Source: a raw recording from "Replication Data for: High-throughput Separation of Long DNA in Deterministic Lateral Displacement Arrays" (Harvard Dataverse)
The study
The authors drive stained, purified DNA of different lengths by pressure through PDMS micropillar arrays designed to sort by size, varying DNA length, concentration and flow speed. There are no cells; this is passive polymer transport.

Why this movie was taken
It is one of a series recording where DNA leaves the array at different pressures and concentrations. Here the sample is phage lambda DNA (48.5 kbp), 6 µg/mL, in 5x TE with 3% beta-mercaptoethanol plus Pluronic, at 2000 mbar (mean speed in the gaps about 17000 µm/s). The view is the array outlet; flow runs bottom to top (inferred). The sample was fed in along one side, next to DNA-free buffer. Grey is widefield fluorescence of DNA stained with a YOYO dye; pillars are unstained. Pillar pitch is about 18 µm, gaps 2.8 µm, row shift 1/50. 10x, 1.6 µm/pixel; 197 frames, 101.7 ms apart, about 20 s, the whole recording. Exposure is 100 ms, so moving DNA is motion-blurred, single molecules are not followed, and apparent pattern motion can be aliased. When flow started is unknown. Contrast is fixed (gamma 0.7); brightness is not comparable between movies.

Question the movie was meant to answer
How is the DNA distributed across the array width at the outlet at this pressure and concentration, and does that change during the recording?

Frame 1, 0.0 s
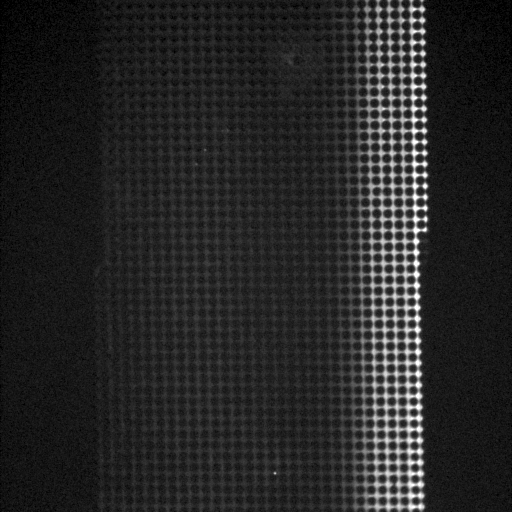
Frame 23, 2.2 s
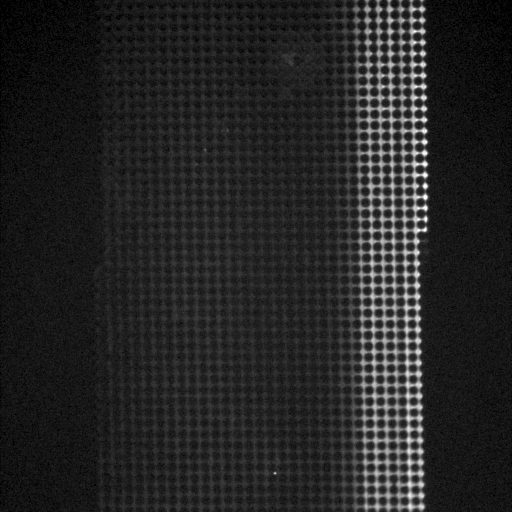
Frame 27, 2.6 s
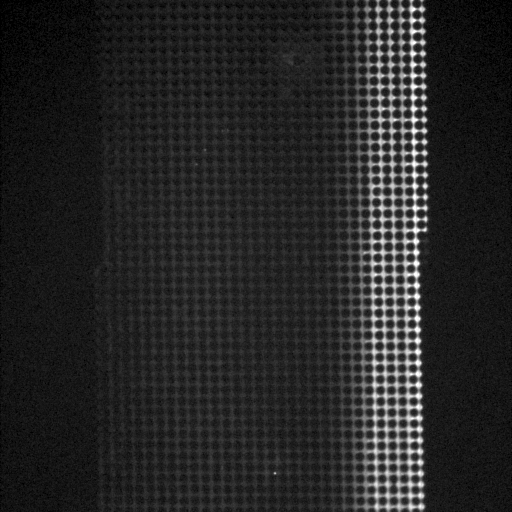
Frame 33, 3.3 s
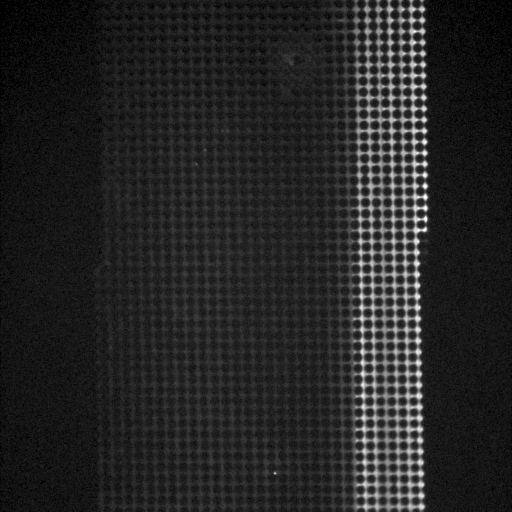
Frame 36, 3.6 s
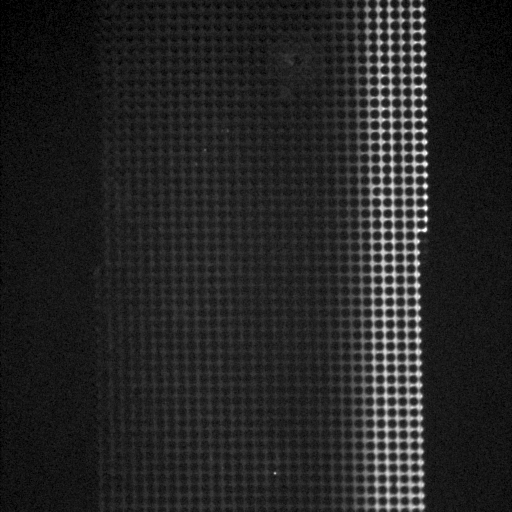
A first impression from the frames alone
Dilute lambda DNA never reaches a steady outlet profile: it switches repeatedly between graded, plateau and sharp-edged states. Frames: the lane-to-lane sharing of YOYO signal changes within one or a few exposures. Examples are graded at 2.8 s, plateau at 3.3 s, graded at 3.6 s, sharp edge at 3.8 s, compact at 4.3 s, and plateaus again at 12.5 and 15.7 s, with no lasting drift. In some intervals flank and core lanes change in opposite directions at nearly constant total (12.2 to 12.5 s), so supply alone does not explain it. Known: steady low-Reynolds-number flow of a simple fluid should give a steady profile, and the reported DNA elastic waves in similar arrays were at 400 µg/mL, far above 6 µg/mL. Inference: either strongly stretched dilute chains can destabilise the flow, or the sample/buffer interface wobbles at the inlet. Nothing in the frames separates these.

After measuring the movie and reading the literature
Dilute DNA stream flickers lane by lane
In three recordings of a dilute DNA solution pushed quickly through a forest of tiny pillars, the emerging stream flickered as patches richer or poorer in DNA were carried along single lanes, while one slow recording was steady; what makes the patches is not known.

Untested first: there is no inlet view, no bead or dye control and only one recording per condition, so the cause of what follows is open.

Lambda DNA at 6 ug/mL is dilute (C/C* 0.065), and a steady outlet profile might be expected. At 2000 mbar it is not steady: 7 of 7 main lanes vary by more than 5% around an undrifting mean, while lanes outside the stream vary 2%. The first reader's frame comparisons hold, including flank lanes rising as inner lanes fall between frames 121 and 124 at nearly constant total. The profile does not, however, switch between distinct states: variation is continuous. The 'sharp edge' is essentially one event, a bright filament in one lane at frames 37-40.

The flicker recurs at 500 mbar (8 of 10 lanes), at 200 mbar (10 of 11; concentration inferred) and at 117 ug/mL (22 of 22), but in 0 of 12 lanes at 20 mbar. Artificial 10-14% patches added to that slow movie were readily detected. The 100 ms exposure smooths and cannot create the variation. At 200 mbar filaments are seen advancing along lanes, and patches travel at about 0.75 mm/s there and 2 mm/s at 500 mbar; the speed at 2000 mbar cannot be resolved. Patch length is about 0.3 mm at 200 mbar and 0.5 mm at 500 mbar, so it is not fixed, as I first claimed.

A simple sideways wobble of the stream explains little: its share of the variance is near chance in all four flickering movies. Lamp flicker and pressure ripple fit poorly.

Two explanations remain almost level. Stretched DNA may generate patches in the array at speed (40%). This fits the absence at 20 mbar and the loss of memory within about a millimetre, although lane mixing could also cause that loss. Or the sample contains clumps (38%), which slow transit smooths away. Several measurements favour clumps: strong skew is always towards bright, patches do not generally grow downstream and shrink at 200 mbar, and amplitude does not rise with speed above 20 mbar or with concentration. Against simple random clumps, dilution about twenty-fold should raise relative noise about 4.4-fold, and only 1.3-1.6-fold is seen.

The nearest paper opened is the source. It reports instability for concentrated T4 DNA and a T4/lambda mix, calls dilute T4 stable, and by caption plots this lambda condition only as an average. What is new is lane-level flicker in dilute lambda DNA. Decisive tests: simultaneous inlet and mid-array recording at short exposure, with beads, and a freshly filtered or re-heated sample.

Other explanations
(a) Clumpy sample (aggregates, residual joined lambda DNA, incomplete mixing), 38%. For: carried with the flow; near-independent lanes; bright-sided skew in all four flickering movies; single-lane filament at frames 37-40; no downstream growth. Against: absent at 20 mbar although injected patches would be seen, though dispersion during the several-minute transit (inferred) could erase clumps first; random clumps diluted about twenty-fold should raise relative noise about 4.4-fold, against 1.3-1.6 seen; the authors heated samples to remove concatemers.

(b) Sample/buffer interface wobble or unstable inlet junction, 14%. For: flank lanes vary most here; common scaling explains 21% of variance against 14% by chance. Against: core lanes vary 8% here and 13-16% at 500 and 200 mbar; rigid shift is at or near chance in 4 of 4 flickering movies (0.08/0.14, 0.11/0.10, 0.12/0.09, 0.03/0.05), slightly above chance in two. A short-memory inlet instability is not excluded.

(c) Pressure-source ripple, 3%. Against: present with both the controller (up to 1 bar) and the custom manifold used above 1 bar; lanes do not move together; timescale shortens with speed.

(d) Molecule-counting noise, 2%. Expected 1-2% if depth is about 10 um (assumed).

(e) Lamp, focus, bleaching, projection or excerpting, 1%. Reference lanes stay at 2%. The 100 ms exposure smooths, so it could hide but not create variance. Other movies are middle excerpts of longer recordings, so 20 mbar is steady only for those 22 s.

(f) Snagging on pillars or debris and release, 2%.

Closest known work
NEAREST: PMC9611613 (opened; source). Same: array, concentration variation of about 0.5 mm along a fast stream. Different: reported for concentrated T4 and a T4/lambda mix, while dilute T4 is called stable. Left as new: lane-level flicker in dilute lambda DNA, in 3 of 3 fast movies and 0 of 1 slow.

PMC10603618 (opened, passages). Same: lambda DNA in pillar arrays, same group, moving concentration variations with speed thresholds. Different: 400 ug/mL, quoted De thresholds about 100-200 for macroscopic waves and 46-190 for microscopic instability, different pillars.

PMC10893274 (opened, passages). Same: concentration fluctuations in pillar arrays. Different: 400 ug/mL, C/C* about 4.

PMC10907231 (opened, passages). States that elastic turbulence is documented for dilute polymer solutions; simulation of a straight channel, no DNA, no pillars.

PMC5430809 (title/abstract only). DNA flow instability in the entangled semidilute regime in a rheometer.

PMC5589773 and PMC6412290 (abstracts only). Elastic turbulence with small amounts of polymer at small scale, not DNA lanes.

The group's earlier wave paper (reference 19 of PMC10603618) was not found in this search tool.

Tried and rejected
Discrete switching between states: not supported here on one or two PCA scores; at 200 mbar three Gaussians fit two scores slightly better than one (BIC -1121 against -1114). Rigid sideways wobble: near chance in 4 of 4 flickering movies. Lamp/focus: 2% in reference lanes, correlation 0.10 with stream total. Duplicates/saturation: none of note. General conservation between lanes: not supported (1.09). Withdrawn from my first report: the exact 4.7 speed ratio and the claim of one fixed patch length, both dependent on a biased speed estimator. For the 117 ug/mL movie the assumed column tilt was wrong (slope -0.01, not +0.02); lane values in checks were discarded and remeasured. The 44-pixel-window CV is not compared because its 20 mbar floor is 6%.

